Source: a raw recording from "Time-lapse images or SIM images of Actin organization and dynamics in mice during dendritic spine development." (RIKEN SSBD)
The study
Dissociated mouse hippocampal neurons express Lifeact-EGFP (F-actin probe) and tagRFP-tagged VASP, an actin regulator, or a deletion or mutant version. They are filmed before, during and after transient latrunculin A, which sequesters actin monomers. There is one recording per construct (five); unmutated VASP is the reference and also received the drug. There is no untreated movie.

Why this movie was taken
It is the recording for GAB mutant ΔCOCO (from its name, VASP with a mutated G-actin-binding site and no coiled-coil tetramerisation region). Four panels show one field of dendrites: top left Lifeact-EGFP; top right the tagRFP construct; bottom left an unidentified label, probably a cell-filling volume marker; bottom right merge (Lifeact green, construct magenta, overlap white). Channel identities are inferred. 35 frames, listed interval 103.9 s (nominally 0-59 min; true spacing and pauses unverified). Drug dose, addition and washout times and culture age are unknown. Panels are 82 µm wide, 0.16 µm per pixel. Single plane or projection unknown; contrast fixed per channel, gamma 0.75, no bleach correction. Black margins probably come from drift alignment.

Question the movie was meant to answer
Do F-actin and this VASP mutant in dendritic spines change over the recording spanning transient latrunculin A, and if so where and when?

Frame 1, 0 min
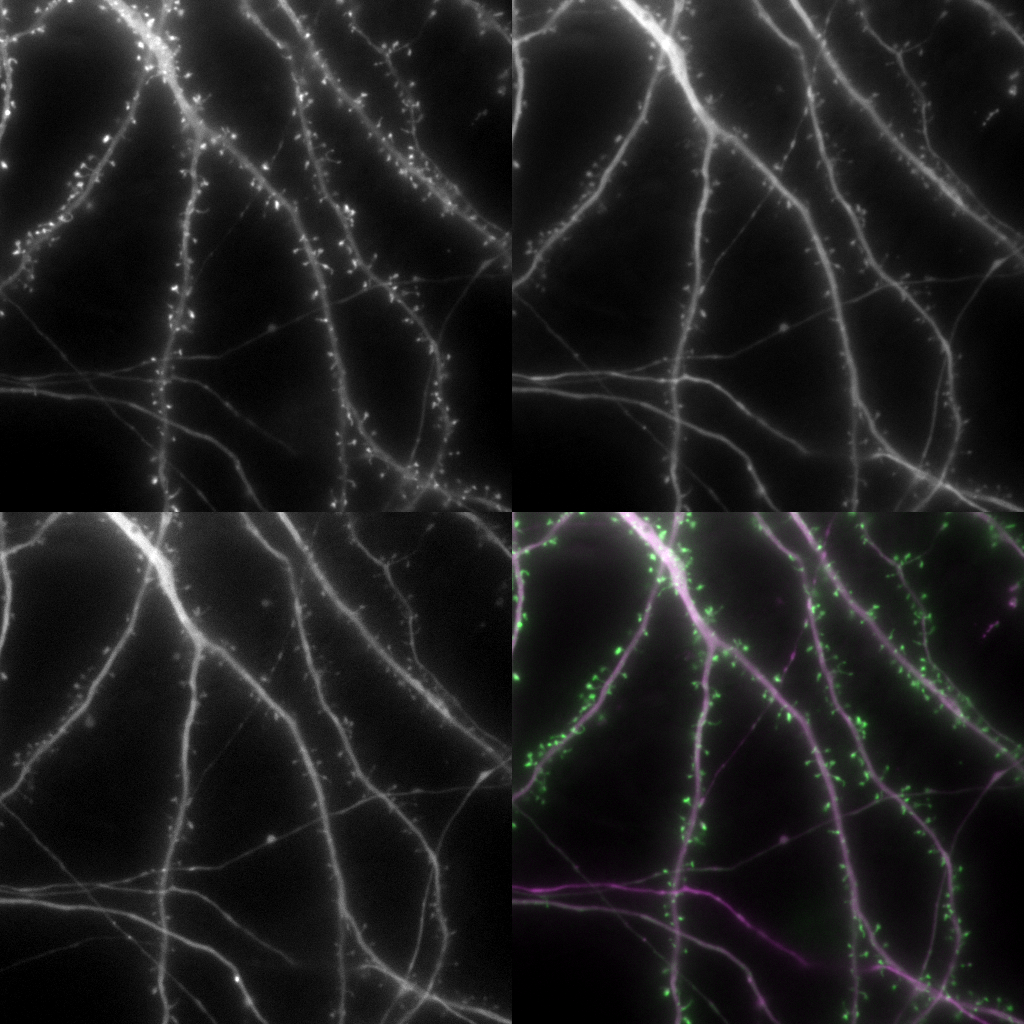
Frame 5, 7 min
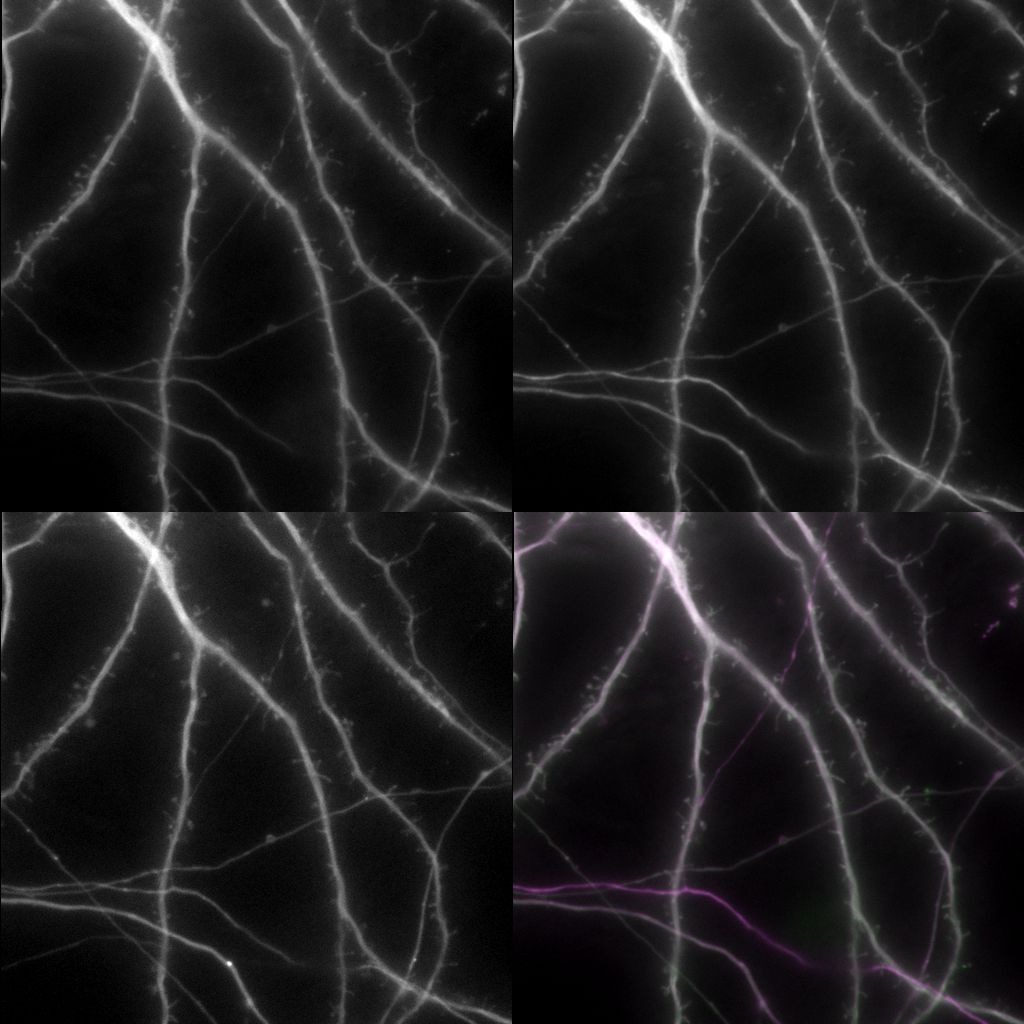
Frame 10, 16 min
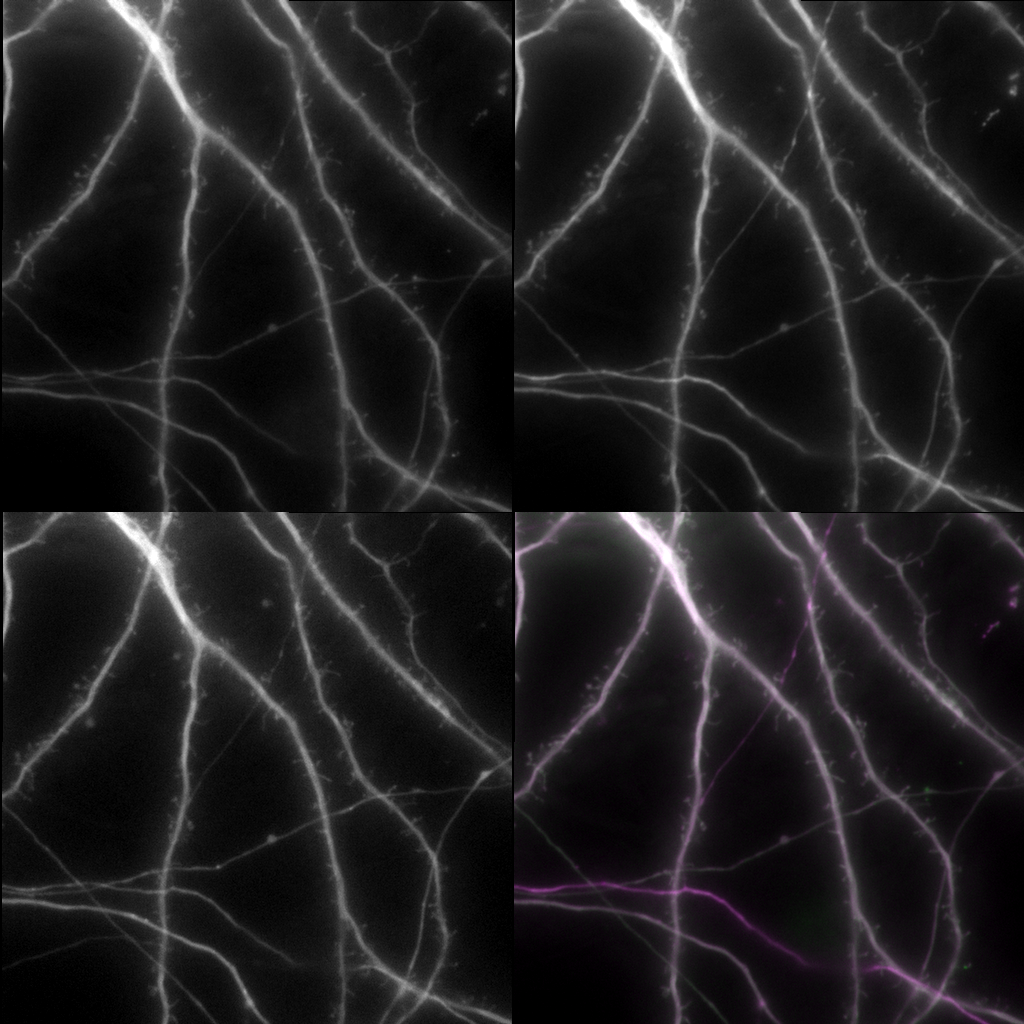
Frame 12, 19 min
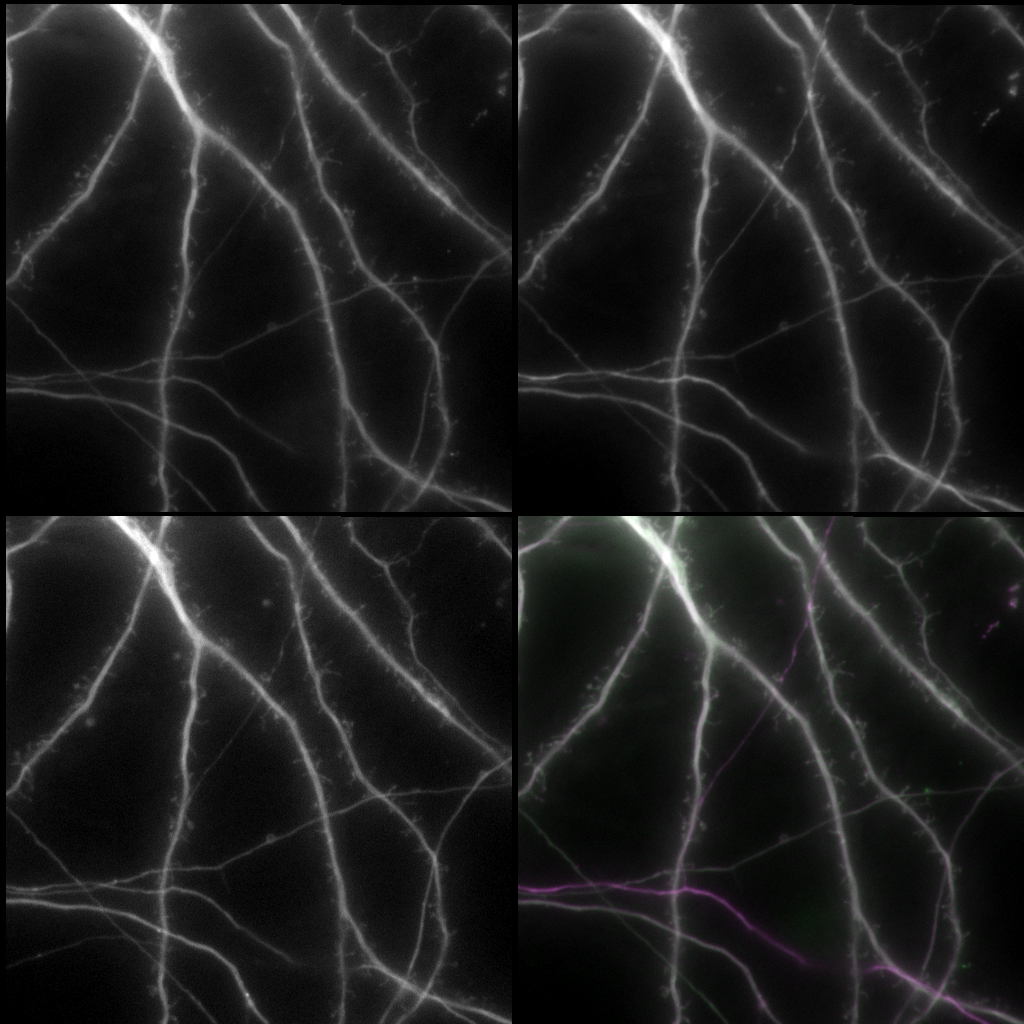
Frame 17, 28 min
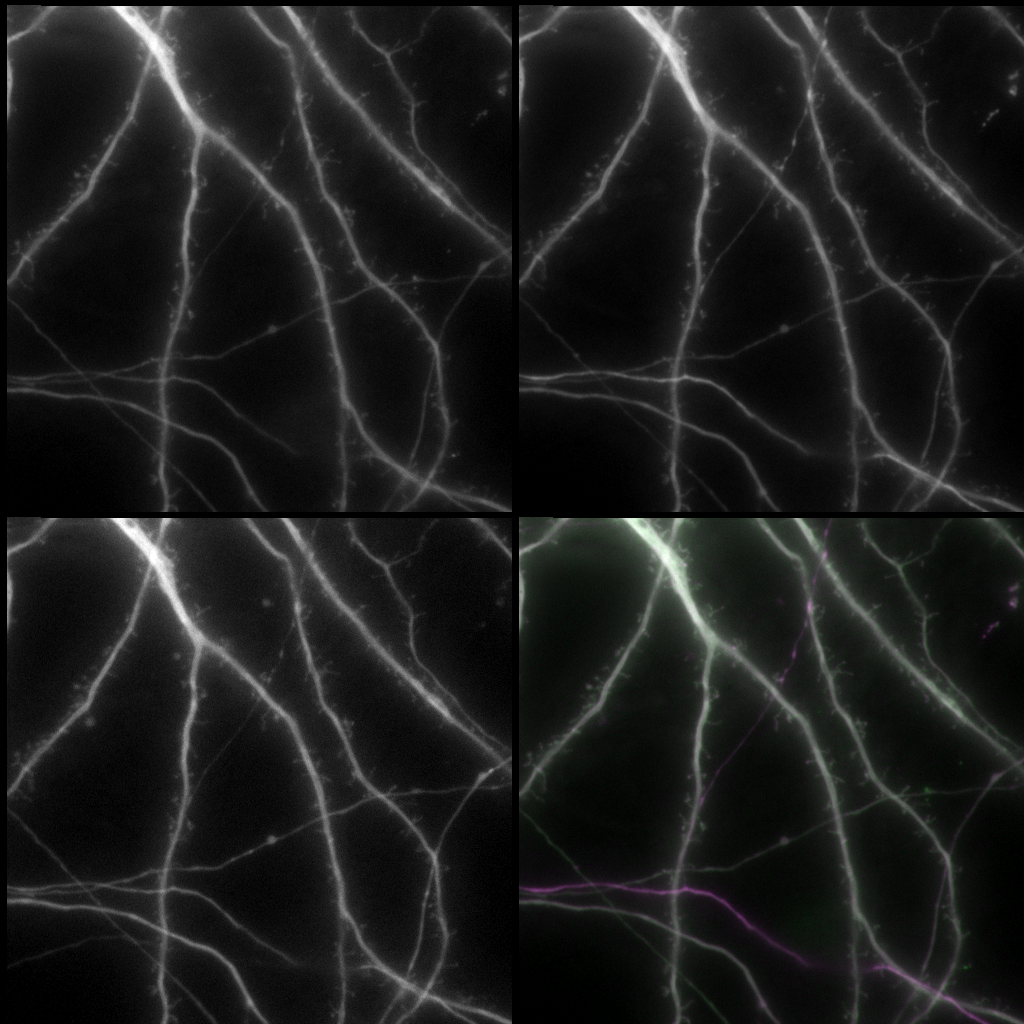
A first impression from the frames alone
Spine F-actin regrows fully, even overshooting, with no surge of the ΔCOCO mutant into heads. Seen: Lifeact heads return strongly from 33 to 40 min while the mutant panel keeps its shaft-filling pattern. From earlier measurements: mutant over volume marker in heads is only about 1.24, 1.17 and 1.27 before, during and after depletion, whereas unmutated VASP in its own recording surges to about 1.9 as actin starts to return. Inference: tetramerisation or monomer binding may be needed for VASP to flood into regrowing spines, but exogenous VASP recruitment is not needed for regrowth here. Endogenous VASP family proteins could supply it, and differences in expression or washout could explain the contrast.

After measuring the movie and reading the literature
Crippled VASP barely gathers in regrowing spines
In one neuron per protein, normal VASP gathered strongly in spine heads just before their actin skeleton grew back after an actin-blocking drug, while a doubly crippled VASP gathered only slightly, although the actin recovered just as well.

First, what could not be tested. Each construct has one cell, the coiled coil was never removed alone, expression is unknown and endogenous VASP family proteins are presumably present. The test meant to separate coiled coil from monomer site also came out unstable.

Latrunculin A empties spines of F-actin by capturing monomers; after washout filaments must be rebuilt. Does VASP gather as this happens? Here the VASP has a mutated monomer-binding site and no coiled coil.

What is seen. Lifeact leaves the heads at frame 4 and returns at frames 20-24, from 1.1 to 2.97 relative to volume, its pre-drug value being 2.93. The brightest hundred spots rise 37% above baseline, but per head the gain is 3-18%, depending on which heads are chosen, while volume grows 14-17%; so actin density does not overshoot.

The mutant is nearly, not wholly, inert. Its ratio to volume goes from 1.07 in the drug to 1.27, about its pre-drug 1.21. At half-rise this is 1.18-fold in 139 heads, 1.16-fold with fixed positions (30 of 136 heads above 1.25), and at most 1.11 after the largest bleed-through correction. Unmutated VASP goes from 1.32 to 2.15, above its own pre-drug 1.48, starting about two frames before Lifeact; 105 of 169 heads exceed 1.25. The contrast survives every choice of heads, block resampling, bleed-through correction and sampling at the slower interval.

The mechanism is inference. The GAB mutant with its coiled coil rises 1.38-fold in 39 heads and its bright heads are visible when volume has risen less, which points to the coiled coil. But in a second set of 22-27 heads the rise is 1.07-1.16, or 1.23 and not different from main (p=0.15). ΔEVH1 likewise differs from main only in the first set. I give tetramerisation 0.35.

Could processing make this? The files may be projections, with fixed contrast and gamma; I undid the gamma, and medians over heads average out rare strong ones. Ratios within one movie resist contrast scaling, but an unknown display offset or projection could change fold sizes between movies; it would hardly create the WT lead over Lifeact.

F-actin returns without a surge of tagged protein in two cells (this and ΔEVH2). It does not follow that VASP is unnecessary.

Source and literature. The paper was not found; file names suggest it makes this comparison. The nearest work opened says that deleting the tetramerisation domain alters Ena/VASP localisation; a monomer-site mutant of EVL keeps its place in dendritic filopodia. What remains is an expected extension to spine regrowth. ΔCOCO alone, replicated at matched expression and without endogenous Ena/VASP, would decide.

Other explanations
1. Differences between single cells in expression or washout. For: one cell per construct, expression not comparable between panels, and different washout lags and intervals. Against: the coarser 104 s interval is excluded as the cause, since WT sampled at 104 s at any phase still peaks at 1.58-1.63. About 0.3.
2. Lifeact bleed-through. Against it for WT: C/V is already up at frames 15-16 while L/V is 1.08-1.13, and the corrected peak is 1.56. For it in main: dC/V tracks dL/V across heads (rho 0.74, slope 0.10) and correction lowers the peak from 1.19 to 1.11. It would make the mutant's rise smaller, so it does not explain the contrast: about 0.05.
3. Head volume or focus. The construct and volume are measured in the same heads and divided; identical spines would have to lose focus in only one channel. About 0.05.
4. The GAB mutation alone explains it. For: with one of two head sets GAB mutant and main do not differ, and GAB mutant is below WT (p=0.03). Against: its rise with 39 heads, and bright heads seen by eye. About 0.25.

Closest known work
Nearest opened: PMC4721544 (passages read; Ena/VASP tetramers). Same: it states that deleting the tetramerisation domain alters Ena/VASP localisation and that a synthetic tetrameric coiled coil gives near-normal localisation. Differs: non-neuronal cells, no spines, no latrunculin recovery. Left as new at most: weak accumulation of a GAB/coiled-coil double mutant in regrowing spines of one cell.
PMC9998662 (passages read; EVL in dendritic filopodia). Same: a G-actin-binding mutant keeps tip enrichment. Differs: EVL needs EVH1 there, whereas our ΔEVH1 shows some rise; filopodia, no drug recovery.
PMC5126706 (passages read): VASP-profilin in fear memory; no such imaging.
PMC7239657, PMC10917064: not opened, abstracts only; non-spine actin or ubiquitylation of VASP.

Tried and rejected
First head set kept only 4 GAB-mutant heads. The second, mask-based set gave weak GAB-mutant (1.07-1.16) and ΔEVH1 (1.07-1.12) rises, no larger than main (1.12-1.15); its mask may include spine heads in the shaft reference (not verified), so the skeleton set is preferred, but the disagreement is reported and persists with one common shaft reference. F-actin density overshoot: rejected. Undersampling: rejected. ΔEVH2 lead: unusable (bootstrap -2 to +13). Shaft construct/volume falls after washout in all movies (about 9% in main to about 25% in the GAB mutant), divided out by the shaft reference. A check ended in an error at its final test, rerun in a check.

